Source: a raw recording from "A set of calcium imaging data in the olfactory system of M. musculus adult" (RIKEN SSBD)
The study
The authors use in vivo two-photon GCaMP imaging in adult mice to compare activity during nasal airflow (natural breathing, artificial sniffing or continuous flow) and during odors, at several levels: sensory neurons, their axon terminals in glomeruli, and mitral/tufted cells.

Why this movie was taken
It is one of a series of short scans of the dorsal olfactory bulb in an anesthetized mouse, showing GCaMP3 in mitral/tufted cell dendrites in glomeruli. No odor is listed. Sniff times and the airflow condition are unknown. Both panels show the same 509 x 64 µm strip, 0.66 µm per pixel. Top (gray): fluorescence, fixed contrast, lightly smoothed. Bottom: dF/F against the mean of the whole movie, with 5 µm blur: black no change, red to yellow to white increasing, blue to cyan decreasing. Because the reference is the movie mean, not a resting baseline, blue need not mean inhibition. 120 frames, 0.069 s apart, 0.0 to 8.2 s. No motion or bleaching correction, so drift or fading may appear as signal. Individual glomeruli are not labelled.

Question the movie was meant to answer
Without a listed odor, does fluorescence in mitral/tufted cell dendrites change over time, and if so where and with what timing?

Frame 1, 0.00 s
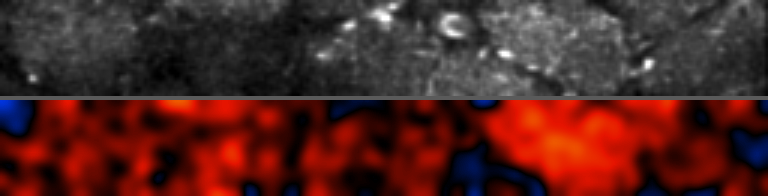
Mitral and tufted cells carry the olfactory bulb's output. Each sends an apical dendrite into a glomerulus, where its tuft receives glutamate from sensory axons that share one odorant receptor. Periglomerular and short-axon cells shape that input, while external tufted cells can amplify it. Other work shows that many sensory neurons also respond to the mechanical force of nasal airflow, so breathing alone can drive glomeruli. GCaMP3 reports calcium entering the tufts through synaptic receptors and voltage-gated channels, smoothing spikes over hundreds of milliseconds. With no odor listed, the movie asks whether these tufts fluctuate, and whether neighbors do so together.

The tufts form patches of grainy neuropil separated by dark gaps, probably vessels or unlabelled cells. The small ring with a dim center is probably a tufted cell body with GCaMP excluded from its nucleus. One patch right of center, about 100 µm across and so the size of a single glomerulus, already holds calcium above its movie average. That elevation stops at the patch's border, and the adjoining neuropil is partly below its own mean, which favors glomerulus-specific activity. The weaker, patchy elevation elsewhere could be shared activity, noise or early fluorescence before bleaching. One frame cannot show whether calcium is rising or falling.

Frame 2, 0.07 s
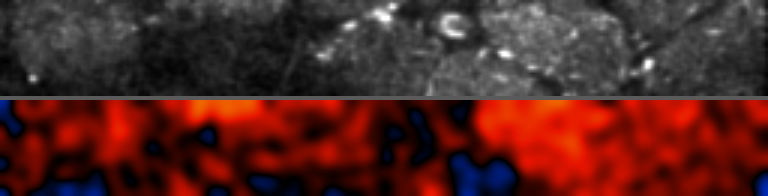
The mitral/tufted tufts in the glomerulus right of center keep their calcium elevated, with no clear rise or fall over 69 ms. GCaMP3 unbinds calcium over hundreds of milliseconds, so a recent burst of input would still show, and persistence alone does not mean the tufts are still being driven. The adjoining glomerulus, below the ring-shaped cell, again has a part below its own mean. Seeing that contrast twice makes random noise less likely and favors separate control of neighboring glomeruli, although tissue drift could also produce a fixed pattern.

Neuropil farther right is now more evenly above its mean. Its tufts may be starting to join in, but one frame's difference is too little to call recruitment. At the left, small elevated spots rearrange within a single frame, faster than GCaMP3 should decay, so they are probably mostly photon noise or slight movement rather than dendritic events.

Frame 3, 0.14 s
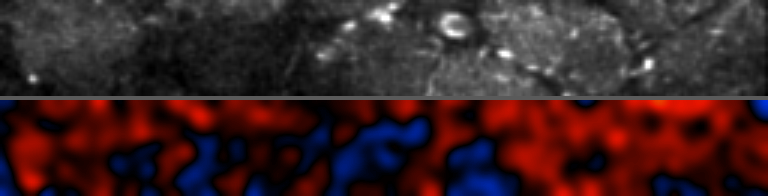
Calcium in the mitral/tufted tufts of the glomerulus right of center may be starting to fall: their elevation drops from about 17% to 9% above the movie mean in 69 ms. A partial drop this fast could fit input ending, with GCaMP3 releasing calcium as the tufts pump it out; at 37 °C its half-decay is roughly 0.13 s (inferred from PMC4630588). Neuropil left of the ring-shaped cell also dips just below its mean, and signal weakens in dim areas with few labelled dendrites. However, neither the ring-shaped cell nor the glomerulus below it dims in this frame, so a shared brightness change or focus shift probably explains little of the drop.

The glomerulus below that cell remains slightly below its mean, so the contrast between neighbors persists, though less sharply because the active one has fallen toward it. Farther right, the elevation has not strengthened evenly and some areas now fall below their mean, weakening the earlier suggestion that those tufts were joining in. One step cannot yet establish a decay.

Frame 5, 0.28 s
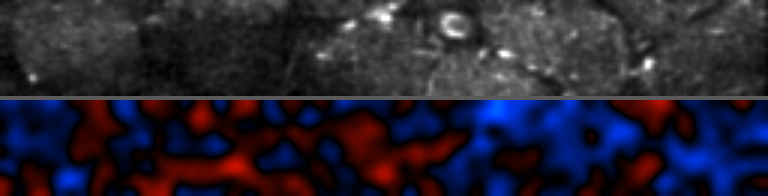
Calcium in the mitral/tufted tufts right of center has probably fallen: their glomerulus went from about 9% above its movie mean to 4% below it within 69 ms, and stayed low in the next frame. The step is steep for GCaMP3, but possible if it still carried substantial calcium above rest, because the indicator can lose only about a third of its bound-calcium signal in one frame. The tissue barely moves, and the ring-shaped cell stays above its own mean at the first low frame, so movement is unlikely to explain the drop. Neuropil left of the ring-shaped cell then rose above its mean while the right-hand glomerulus did not recover. This favors real loss of calcium, as sensory input wanes and the tufts clear it.

Neuropil farther right is also mostly low, so these regions may share a falling phase, perhaps of a breathing-linked input, though sniff times are unknown. The glomerulus below the ring-shaped cell has hardly changed for four frames while its neighbor lost over 20%. Their contrast has gone only because the neighbor fell to meet it, which strengthens the case for separate control.

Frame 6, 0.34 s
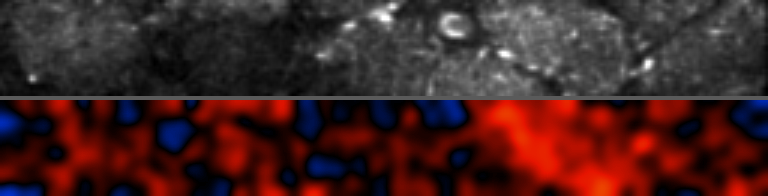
The mitral/tufted tufts right of center probably take up calcium again: within 69 ms their glomerulus swings from about 5% below its movie mean to 14% above it, the strongest and most continuous elevation in the strip. Synaptic drive and dendritic spikes can load tufts this fast, since GCaMP3 rises more quickly than it decays. The elevation fades toward the ring-shaped cell, and the glomerulus below that cell rises by only about 6%, so a contrast between neighbors returns.

Neuropil farther right rises almost as much, by about 15%, and the far-left neuropil less, so several glomeruli may share this input. The ring-shaped cell stays steady and its surroundings do not shift measurably, so movement or a shared brightness change is a poor explanation for the large rises. The quick rebound suggests that the dip was a trough between rhythmic, perhaps breathing-linked, inputs. Only repeated cycles could show this.

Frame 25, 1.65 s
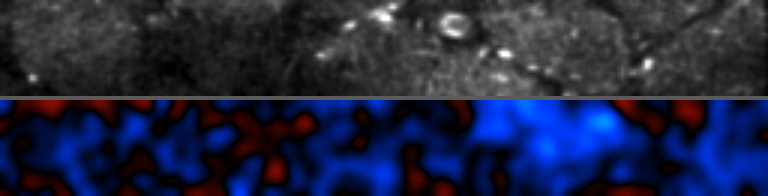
The mitral/tufted tufts right of center are in the trough of a repeating calcium cycle. Their glomerulus climbs from 11% below its movie mean to 6% above it within about 69 ms, peaks near 1.45 s at 10%, then falls over three frames to its present low. Troughs recur about 0.35 s apart, near 2.9 Hz, within the 2-4 Hz breathing range of anesthetized rodents (PMC7378796), so airflow-driven sensory input probably loads the tufts each cycle and they clear calcium between inputs. The early dip, which I had left open, now looks like such a trough.

The glomerulus below the ring-shaped cell does not follow this cycle. Its calcium jumped from 7% below to 9% above its mean at 1.31 s, while its neighbor was low, and took about 0.3 s to return below its mean. This slower, separate transient favors different input or local inhibition. Breathing also moves the brain, but the tissue shifts by no more than about 0.15 µm and the ring-shaped cell does not dim with its neighbor, so movement can explain little of the cycle. Without a sniff trace, the breathing link remains an inference.

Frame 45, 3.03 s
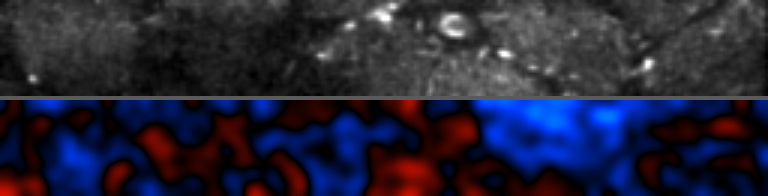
The mitral/tufted tufts right of center keep cycling and show no clear run-down: about four cycles on, their glomerulus is back in a trough about as deep as before. Successive troughs, at 2.69 and 3.03 s, are again about 0.34 s apart. Between them, calcium rises over two frames, appearing first in the lower part of the glomerulus, peaks at 2.83 s, then falls over three. Recurrence with little loss fits rhythmic airflow input, probably tied to breathing, with little adaptation so far.

Tufts left of the ring-shaped cell had their own event. At 2.34 s their calcium was rising to 9% above its mean while the glomerulus right of center sat 12% below, and at 2.41 s it reached 16%. Two glomeruli moving in opposite directions cannot share one brightness change, so input, intrinsic bursting or inhibition must differ between them.

The present trough stays mostly within the right-of-center glomerulus, while the ring-shaped cell holds its brightness and fine processes stay in place, which favors local calcium loss over movement. Part of the glomerulus below the ring-shaped cell is now above its mean, as at 1.31 s, but it was not at 2.69 s, so a fixed phase lag between neighbors is not established.

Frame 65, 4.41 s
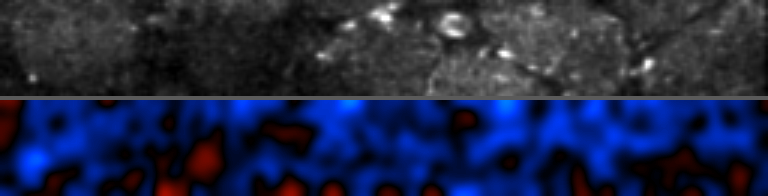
The mitral/tufted tufts right of center still cycle at about 0.34 s, roughly four cycles on, so rhythmic, probably breathing-linked input continues. Their glomerulus was in a deep, mostly local trough at 4.07 s, peaked at 4.20 s, then fell to the present shallower trough.

Other glomeruli added events of their own. Tufts left of the ring-shaped cell rose to 21% above their mean by 3.24 s, when the right-of-center glomerulus was near its mean, and rose again at 3.51 s. Tufts at the far right reached 23% at 3.86 s and were still 17% up at 3.93 s, after their rhythmic neighbor had dropped back. The glomerulus below the ring-shaped cell was 10% up at 3.31 s while its neighbor was 11% down. Each event fills one glomerulus, as expected if its tufts share receptor axons and local excitation; extra sensory input or external tufted cell bursting could produce them.

The present trough differs in being shared by most of the strip. The ring-shaped cell and sparsely labelled tissue dimmed together at 4.34 s, so a focus or background change probably contributes here. Bleaching alone is unlikely, because much of the strip was above its mean 0.2 s earlier. The earlier lower-first rise need not mean that those dendrites lead: the lower part also falls first, as line-by-line scanning could produce.

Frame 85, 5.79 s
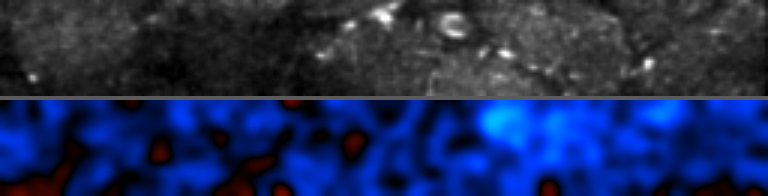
The mitral/tufted tufts right of center keep following the roughly 0.34 s rhythm, with four more cycles since the last trough. The present trough is deeper than that one and about as deep as the trough one cycle earlier, so the shallow dip at 4.41 s did not mark run-down. Calcium climbed over two frames to a peak at 5.58 s and fell over three, consistent with repeated, probably airflow-driven input and clearance between inputs.

The glomerulus below the ring-shaped cell stayed largely below its mean at that peak, as it partly did at 4.20 s, again favoring weaker drive or separate inhibition there. The far-left neuropil was still elevated at 5.65 s and partly so at 5.72 s, after calcium right of center had fallen. That may mean later input, but one cycle cannot establish a lag. The trough now reaches even sparsely labelled tissue and the ring looks less closed, so a focus shift probably deepens it.

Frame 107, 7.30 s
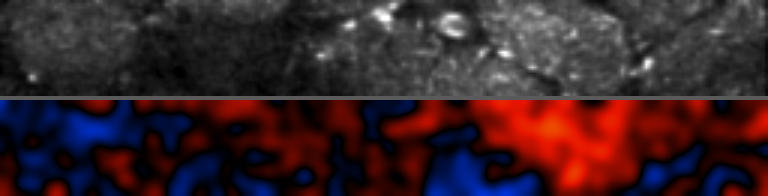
The mitral/tufted tufts right of center keep their roughly 0.34 s calcium rhythm: trough to trough, four more cycles have passed since 5.79 s. Their calcium fell to a trough at 7.17 s about as deep as before, then rose over two frames to the present strong elevation. Repeated, probably breathing-linked input therefore still loads them without visible run-down.

The glomerulus below the ring-shaped cell, which barely follows this rhythm, produced its largest event so far. Its calcium jumped to 13% above its mean at 5.99 s, dipped, climbed to 17% at 6.27-6.34 s and returned to its mean near 6.5 s. It stayed high through its neighbor's trough at 6.13 s and was still 11% up at 6.41 s, when the neighbor was 10% down. Two bursts about one cycle apart may have summed here, since GCaMP3 clears slowly. These tufts can therefore be driven strongly, so the glomerulus is not simply silent. Afterward it settled back below its mean.

Tufts at the far right repeated their earlier kind of event: they were the most elevated in the strip at 6.96 s, at 19%, and still 10% up at 7.03 s, when the right-of-center glomerulus was back at its mean. They are near their mean at the present peak. Occasional extra input or external tufted cell bursting fits this better than one shared brightness change.

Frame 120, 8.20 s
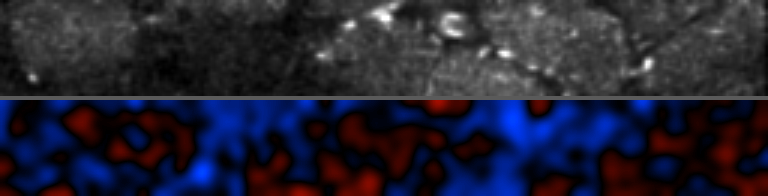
The mitral/tufted tufts right of center end the movie in another trough, two to three cycles after the last peak, so rhythmic, probably breathing-linked input has driven them throughout. Their last two peaks, at 7.65 and 7.99 s, are each about 19% above the mean, as high as any before, so there is no run-down. Calcium rose from a trough at 7.86 s to the last peak, stayed high at 8.06 s, then fell below its mean, again about 0.34 s from trough to trough.

The far-left glomerulus had its largest event so far, 13-15% above its mean at 7.65-7.72 s, and was still 11% up at 7.79 s after the rhythmic glomerulus had fallen back. Tufts left of the ring-shaped cell were then about 10% below their mean, yet they jumped to 18% at 7.99 s and stayed partly elevated at 8.13 s. Input, intrinsic bursting or inhibition therefore varies between cycles and between glomeruli. The glomerulus below the ring-shaped cell stayed near or below its mean, so its neighbors' peaks did not recruit it.

Far-right tufts rose with the rhythmic glomerulus at 7.65 s and had no separate event here. Sparsely labelled tissue dims somewhat in the last two troughs, but the ring-shaped cell changes little, so out-of-focus signal or slight background change is likelier than large movement.

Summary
Mitral/tufted cell tufts take up calcium when receptor axons excite their glomerulus, then clear it, while local interneurons shape the response. Other work shows that airflow alone can excite many receptor neurons. Here, tufts in the glomerulus just right of the ring-shaped cell begin elevated (0.00 s), dip by 0.28 s and rebound at 0.34 s. Their fluorescence then cycles to the end: about 24 peaks, one every 0.35 s (2.9 Hz), within the 2-4 Hz breathing range of anesthetized rodents (PMC7378796). The swing averages about 22% peak to trough, and peaks remain strong at 7.3-8.0 s, so there is no run-down. Most rises take two frames and falls three. The steep falls suggest modulation on top of standing calcium, since GCaMP3 needs roughly 0.13 s to lose half its signal at 37 °C (inferred from PMC4630588). Other glomeruli follow the rhythm more weakly and add separate events: left of the ring-shaped cell near 2.4, 3.2, 3.5 and 8.0 s, far right near 3.9 and 7.0 s, below the ring-shaped cell at 6.0-6.4 s, and far left near 7.7 s.

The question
Yes: fluorescence changes without a listed odor, in two patterns. A regular 0.35 s cycle is strongest right of the ring-shaped cell, about half as strong at the far right, weaker at the far left and nearly absent in the glomerulus below the ring-shaped cell. Averaged over all cycles, the far-left and far-right tufts follow by about 25 and 18 ms, less than half a frame. The second pattern is irregular events that each fill one glomerulus and last about 0.1-0.5 s. Movement explains little: the tissue shifts by about 0.05 µm with the cycle, and the ring-shaped cell and the glomerulus below it vary by only about 1%, against 12% in the rhythmic glomerulus. Broad dimming near 4.3 and 5.8 s, which includes the ring-shaped cell, is the exception. Three other scans of this series show a similar 2.8-2.9 Hz rhythm confined to some glomeruli. Without a sniff trace or airflow record, the breathing link remains an inference.

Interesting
1. Adjacent glomeruli are nearly independent. The one below the ring-shaped cell does not follow its neighbor's rhythm, yet rose 17% above its mean at 6.3 s and stayed high through the neighbor's trough at 6.13 s. Its receptors may be less airflow-sensitive, or local inhibition stronger. High confidence that they differ, low on the cause. Test: record sniffing, image sensory terminals alongside tufts, and block GABA receptors.

2. Peak size varies between cycles: strong near 4.9 and 7.65 s (17-19% above the mean), weak near 3.2 and 5.9 s (5-6%). Breath depth or circuit state could set this gain, but about five frames per cycle can miss peaks, and a focus change overlaps the 5.8 s trough. Low to moderate confidence. Test: faster imaging with a calcium-insensitive reference dye during constant-amplitude artificial sniffs.

3. Single-glomerulus events occur without a listed odor and often outlast the rhythmic peak. External tufted cells burst intrinsically and excite mitral and tufted cells (PMC13116878), so they could synchronize a whole glomerulus; irregular sensory input or a stray odor could too. High confidence in the events, low in the cause. Test: longer recordings in filtered air, then with glutamate receptors blocked.

